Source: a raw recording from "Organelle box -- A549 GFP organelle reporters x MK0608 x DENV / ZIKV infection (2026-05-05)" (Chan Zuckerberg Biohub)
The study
Live A549 human lung adenocarcinoma cells carrying one GFP organelle marker and one mCherry virus reporter are imaged in 3D, uninfected or infected with dengue or Zika virus, with MK-0608 (an inhibitor of viral genome replication) or its solvent DMSO.

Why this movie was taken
It is one of 16 fields from well F3, uninfected with 30 µM MK-0608, a drug-only control to set beside uninfected DMSO (F2) and Zika with DMSO (F4). Fields of a well may overlap and are not independent replicates. Top left: GFP-TOMM20 (mitochondrial outer membrane), maximum projection that may miss part of the cell depth. Top right: label-free phase, one plane. Bottom left: mCherry pAL17, a Zika translocation sensor; from general knowledge, such sensors are anchored in the endoplasmic reticulum and enter the nucleus once cut by viral protease. Bottom right: merge, GFP green, mCherry magenta. Four frames at 0, 6, 12 and 18 h after the first; 0.353 µm per pixel. Cells can move, divide or detach unseen between frames. Gamma 0.7, fixed contrast, bright parts may saturate; no bleaching, drift or focus correction.

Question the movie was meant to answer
Without virus but with the drug, do the mitochondria, the sensor's location, or cell number and shape change over 18 h, and how?

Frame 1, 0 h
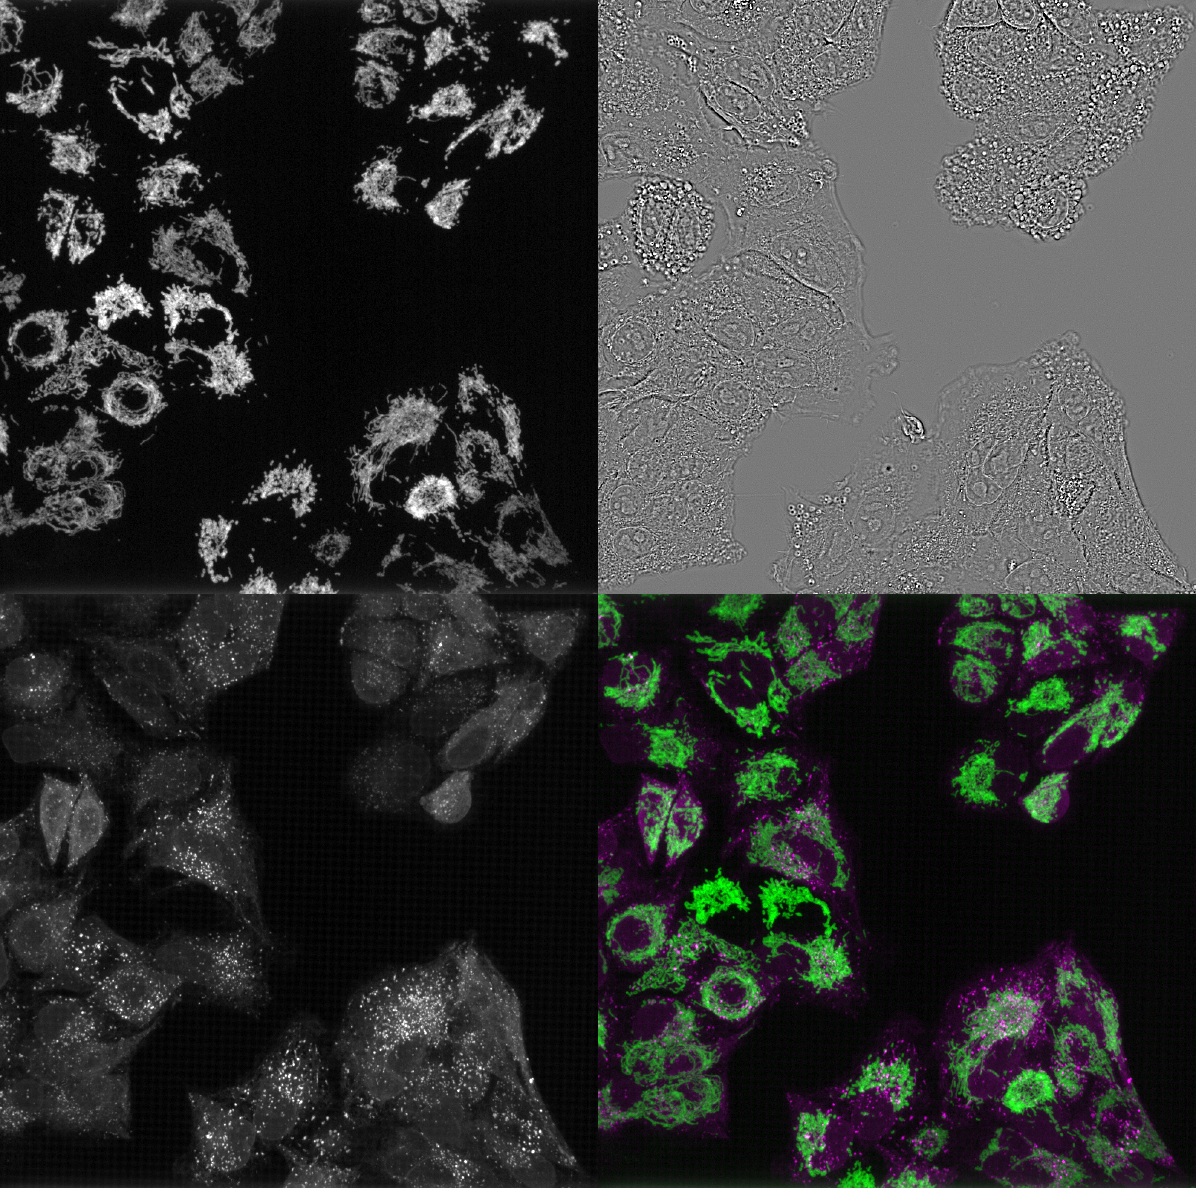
These A549 cells are lung epithelial tumour cells that crawl, divide and hold together in sheets. TOMM20, an import receptor on the mitochondrial outer membrane, outlines a network that normally remodels by fusion and fission. The sensor should stay on the endoplasmic reticulum, because without virus there is no viral protease to release it to the nucleus. MK-0608 is a nucleoside analogue aimed at the viral polymerase. Some related 2'-C-methyl nucleosides can also inhibit mitochondrial RNA polymerase, so mitochondria are a sensible place to look for side effects, although TOMM20 reports shape rather than respiration.

The cells form spread islands around open substrate, with thin, ruffled lamellae at free edges. Mitochondria gather around the nuclei, sometimes as complete rings; some cells hold long filaments, others short, dense pieces, so the population is already mixed. The sensor is faint and diffuse, with many cytoplasmic puncta, perhaps lysosomes or aggregates, and no nucleus clearly stands out above its cytoplasm, as expected without protease. Two compact, mirror-image cells pressed together within a rounded, granular outline are probably daughters of a recent division; their bright sensor may partly reflect thickness. The upper island is rich in refractile granules, whose identity and relation to the drug one frame cannot settle.

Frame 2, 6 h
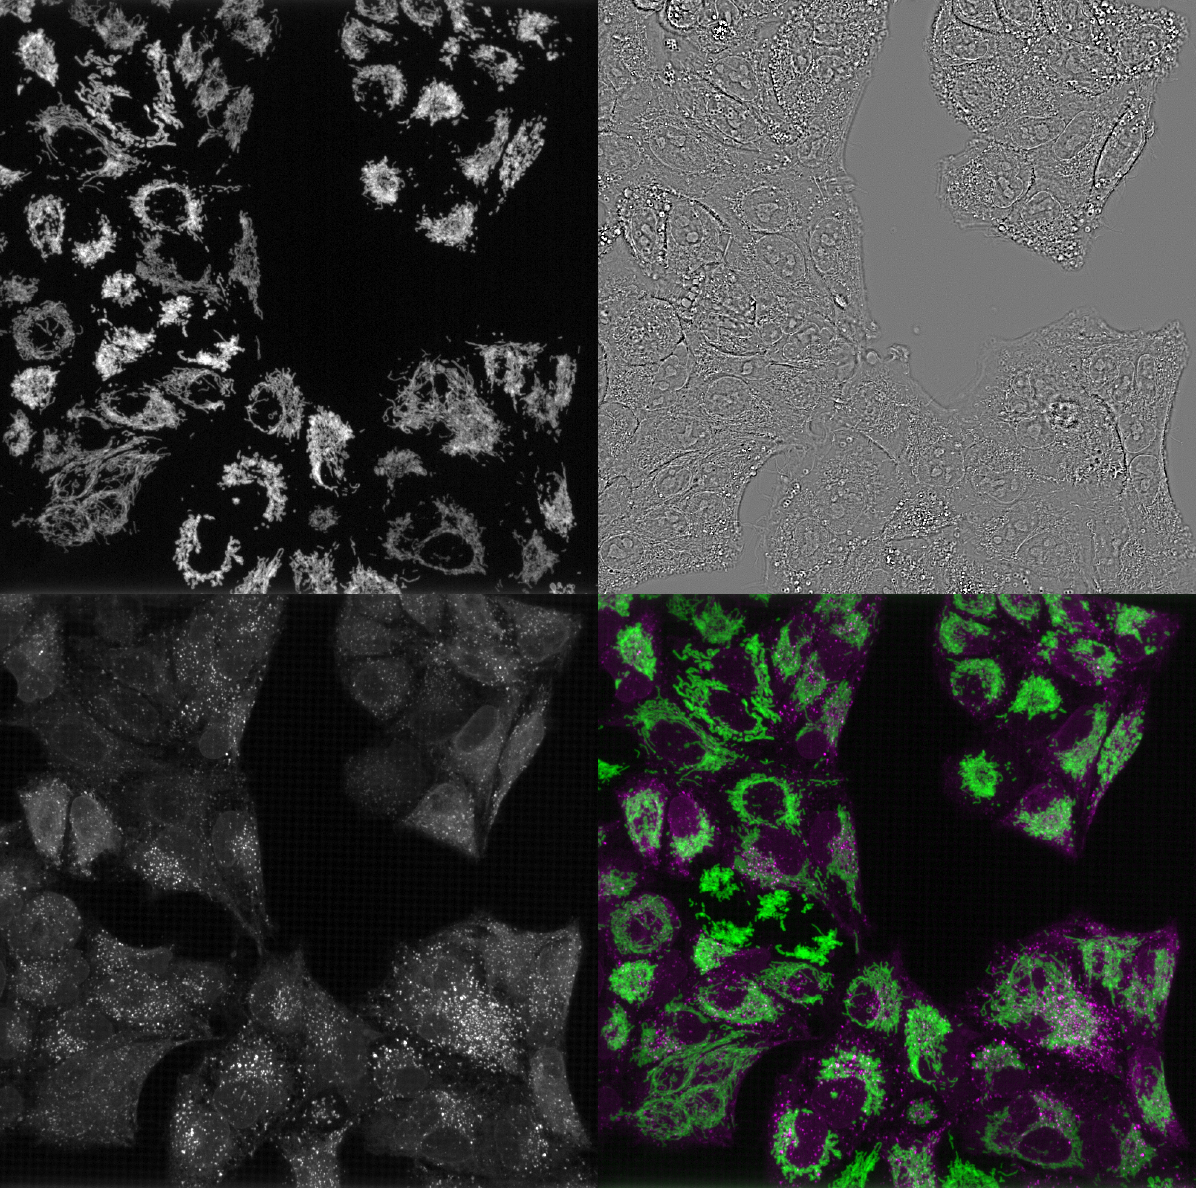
The cells are closing the open substrate by spreading and crawling: the left sheet and the lower island, separate at 0 h, now meet across a broad bridge with ruffled free edges above and below it. The mirror-image pair has flattened into two neighbouring cells, each with its own nucleus, supporting the reading that they are daughters spreading after mitosis. The sensor-bright cell at the tip of the upper island has also flattened. More cells now occupy the field, but division and immigration cannot be separated at 6 h spacing.

The upper island's granules have thinned and its nuclei are clearer, which argues against steadily worsening vacuolation, although focus could contribute. Mitochondria have rearranged as cells changed shape, yet long networks persist beside short, dense clusters, so there is no population-wide fragmentation. The sensor remains mostly diffuse and punctate; some nuclei are faintly visible, but none shows clear accumulation.

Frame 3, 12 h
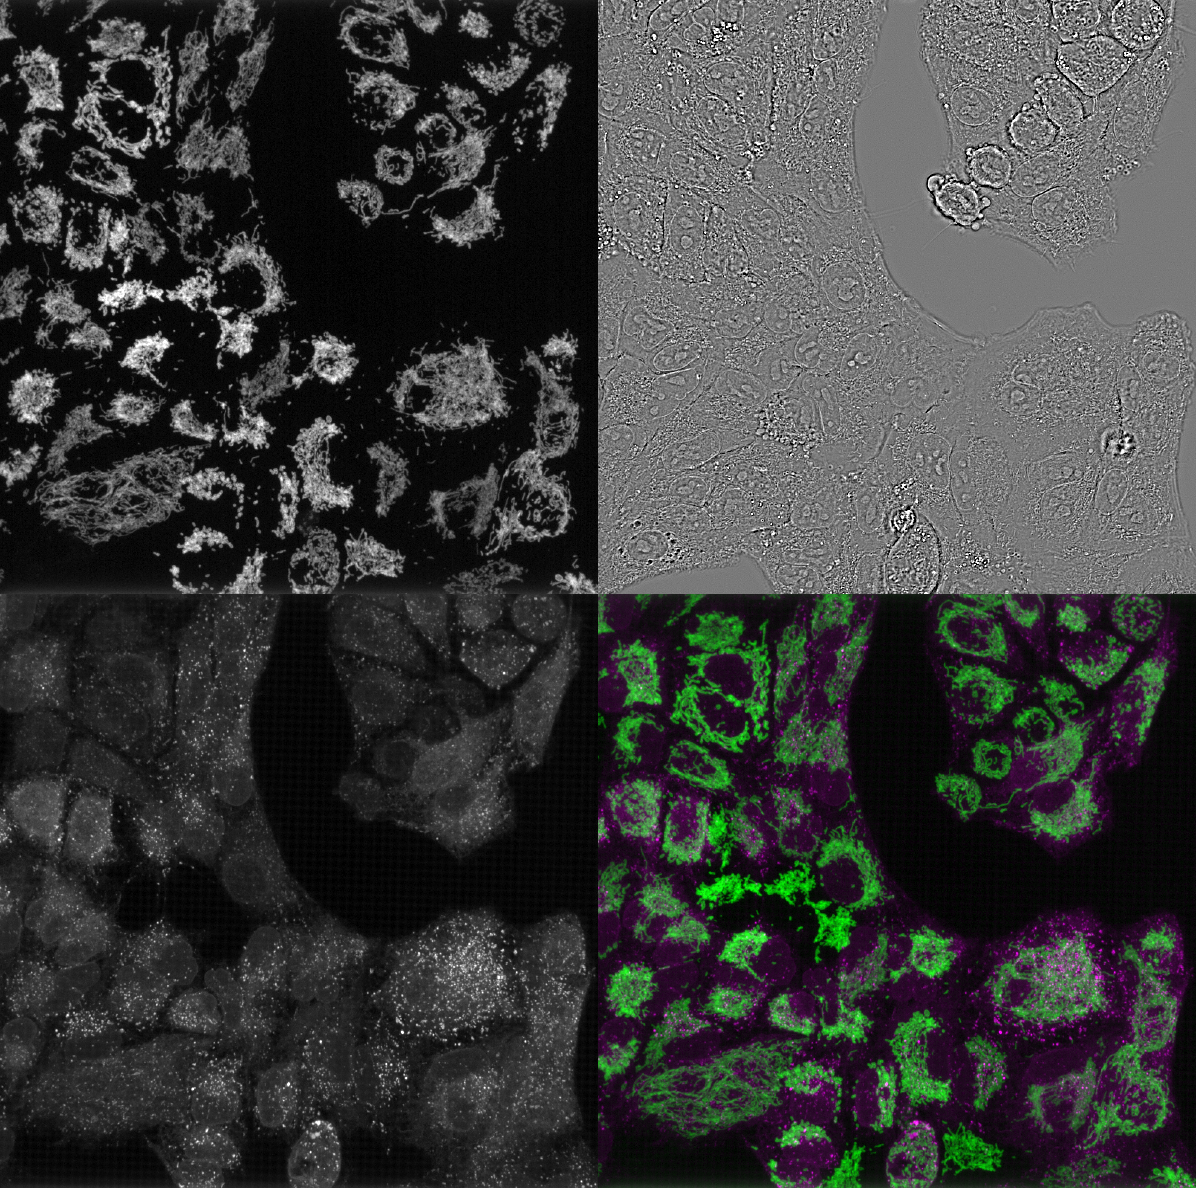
The left and lower cells now form one continuous sheet: they have filled most of the notch between them, and their shared margin runs as a smooth concave arc around the open substrate. Crawling probably did most of this, and a contractile actin cable could smooth such an edge, but actin is unlabelled.

The upper island behaves differently. A chain of cells along it has become compact and sharply outlined, ending in a blebbing cell at the free edge. The four nearest the edge look like two neighbouring pairs, the two outermost about 15 µm across, as newborn sisters would. Their mitochondria still form rings or filaments, and a thin TOMM20-positive strand runs from the blebbing cell toward its neighbours, probably within a stretched process. Recent division therefore seems likelier than early death, though simple retraction remains possible.

In the lower sheet another cell has rounded into an oval beside a small refractile body, with short, dispersed mitochondria and bright sensor; it may be entering or in mitosis, while the body is probably a dead remnant. At the lower left, dark granules now surround one nucleus.

Elsewhere, long networks persist beside dense clusters, so mitochondria still show no shared shift. The sensor stays diffuse and punctate; some nuclei are faint discs, no brighter than their cytoplasm, without protease-like accumulation.

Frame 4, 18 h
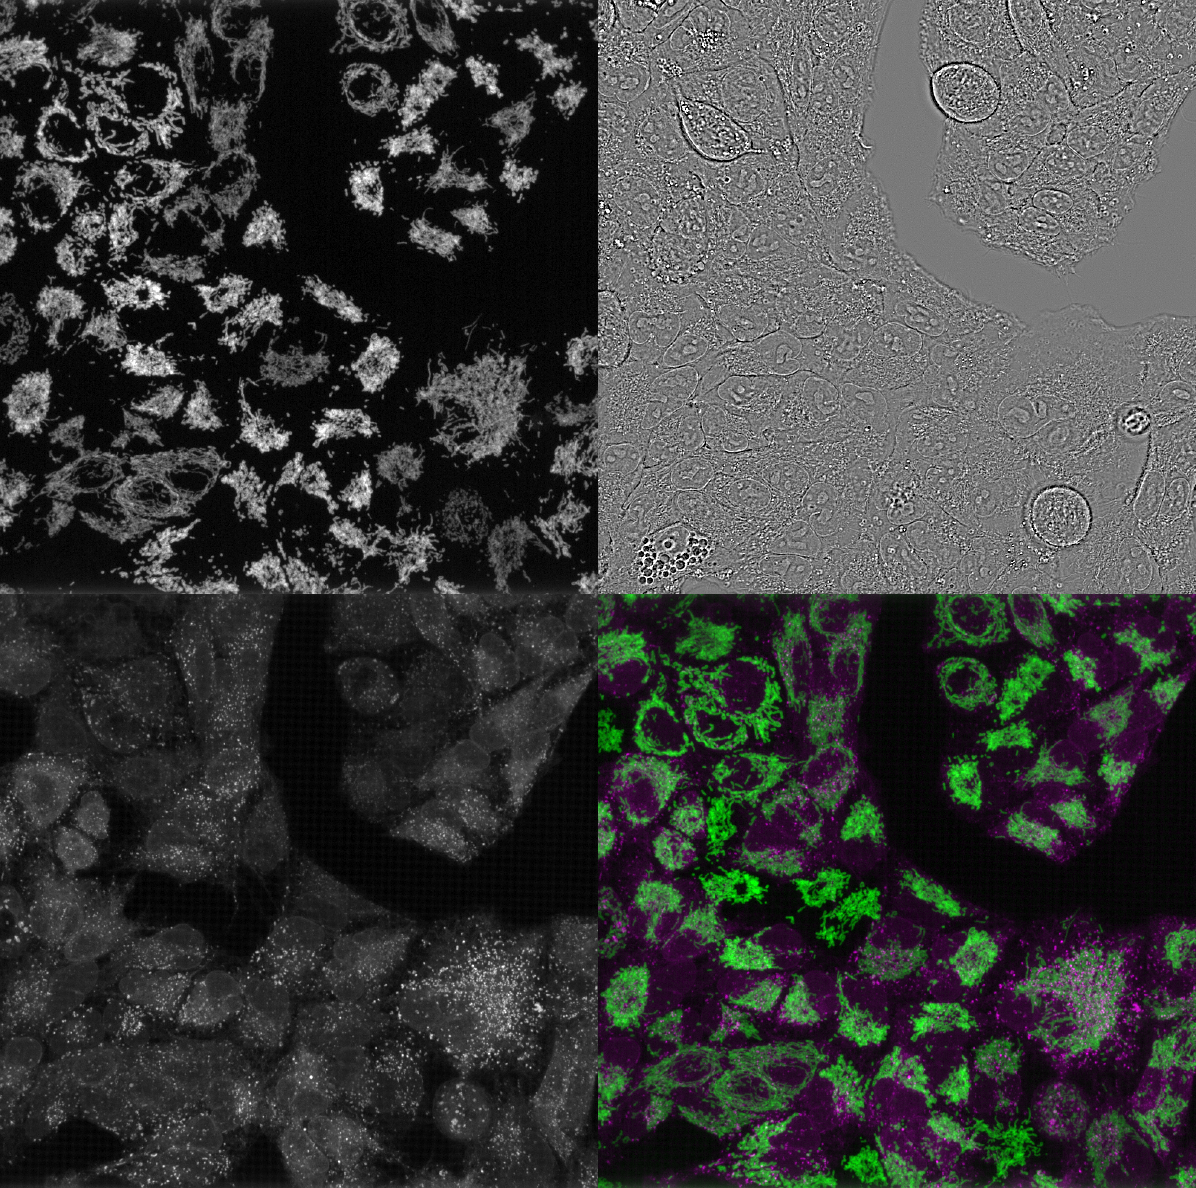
The upper island has relaxed into a flat, angular sheet: the chain of compact cells and its blebbing end are gone, with spread cells and compact mitochondrial clusters in their place. The island holds at least as many nuclei as before, so respreading, probably after division, fits better than death, although detachment of an occasional cell cannot be excluded. Other cells are now rounded, one at the island's edge and one in the lower sheet, each 20–25 µm across with no visible nuclear outline. The one in the lower sheet has faint, scattered, short mitochondria, as expected in mitosis, but its chromosomes are unlabelled. Meanwhile the left sheet has advanced into the concave corner, and cells now cover about 92% of the field.

Compact mitochondrial clusters are more numerous because there are more cells: the area each cluster occupies and the length of mitochondrial branches are close to those at 0 h, and long networks persist around oval nuclei in the lower-left sheet. The granule-bearing cell next to that network has filled with large vacuole-like bodies, an isolated stress-like change. The large cell of the lower sheet, with a lobed nucleus or several nuclei, keeps its dense sensor puncta, perhaps in lysosomes, as it has since 0 h, and no nucleus shows clear accumulation. Over 18 h the drug-treated cells kept spreading and probably dividing, without evident collapse.

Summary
These lung tumour cells crawl, spread and probably divide as a sheet while each remodels its mitochondria. At 0 h, islands surround open substrate. By 6 h the left and lower islands have met, and by 12 h they form one sheet with a smooth concave margin, which keeps advancing to 18 h. Cover rises from about 73% to 84, 88 and 92%. More cells occupy the field, probably through division plus immigration. In the upper island, granules thin by 6 h; several cells are compact and one blebs at 12 h, probably newborn sisters, yet at 18 h the island is spread again with no fewer nuclei. Rounded cells in the lower sheet at 12 and 18 h and at the island's edge at 18 h are probably in mitosis.

TOMM20 outlines long networks beside dense perinuclear clusters throughout. The sensor stays diffuse and punctate, as expected without a protease to cut its anchor. Isolated refractile bodies suggest occasional death, but the population does not collapse.

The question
The movie answers largely. Cell number and coverage rise across all four frames: separate mitochondrial clusters go from about 38 to 64. Mitochondria show no shared change, since area per cluster and branch length hold steady, as they do in the vehicle fields; the extra compact clusters reflect extra cells. The sensor in sampled nuclei is about 0.7–1.1 times that in cytoplasm, whereas Zika-infected nuclei with clear translocation reach about 3.5–4.5 times by 18 h, so the negative is meaningful. Puncta are present from 0 h and also in vehicle cells, so the drug need not cause them; red fluorescent tags can be cleaved off and accumulate in lysosomes (PMC10085801). Two vehicle fields gained cover similarly (52 to 74% and 66 to 88%). Thus 30 µM MK-0608 causes no obvious toxicity here. A few fields from one well per condition cannot exclude a modest slowing of growth, and TOMM20 does not report respiration, where 2'-C-methyl nucleosides could act by blocking mitochondrial RNA polymerase (PMC3499576).

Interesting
A patch of TOMM20-bright cells in the left sheet carries almost no sensor at any time, near background in cytoplasm and nuclei alike. Two such cells at 0 h become three or four mitochondrial clusters by 6 h, and at least three remain to 18 h. It may be a dividing clone that lost or silenced the sensor, and would score falsely negative if infected. Confidence is moderate; test by mCherry staining, sorting and frequent tracking.

The sensor-bright mirror-image pair at 0–12 h appears at 18 h as one larger cell and two small, touching cells. One sister may have divided. If the pair was newborn at 0 h, that cycle would be unusually short, so perhaps it was older. Confidence is low; test with a histone marker and 10-minute imaging.

The lower-left vacuolated cell at 18 h probably follows from dark granules around a nucleus there at 12 h. Swollen endosomes, macropinosomes or lipid droplets are possible. Confidence is moderate for progression, low for cause; test with dextran, LAMP1 and lipid dyes, with and without drug.

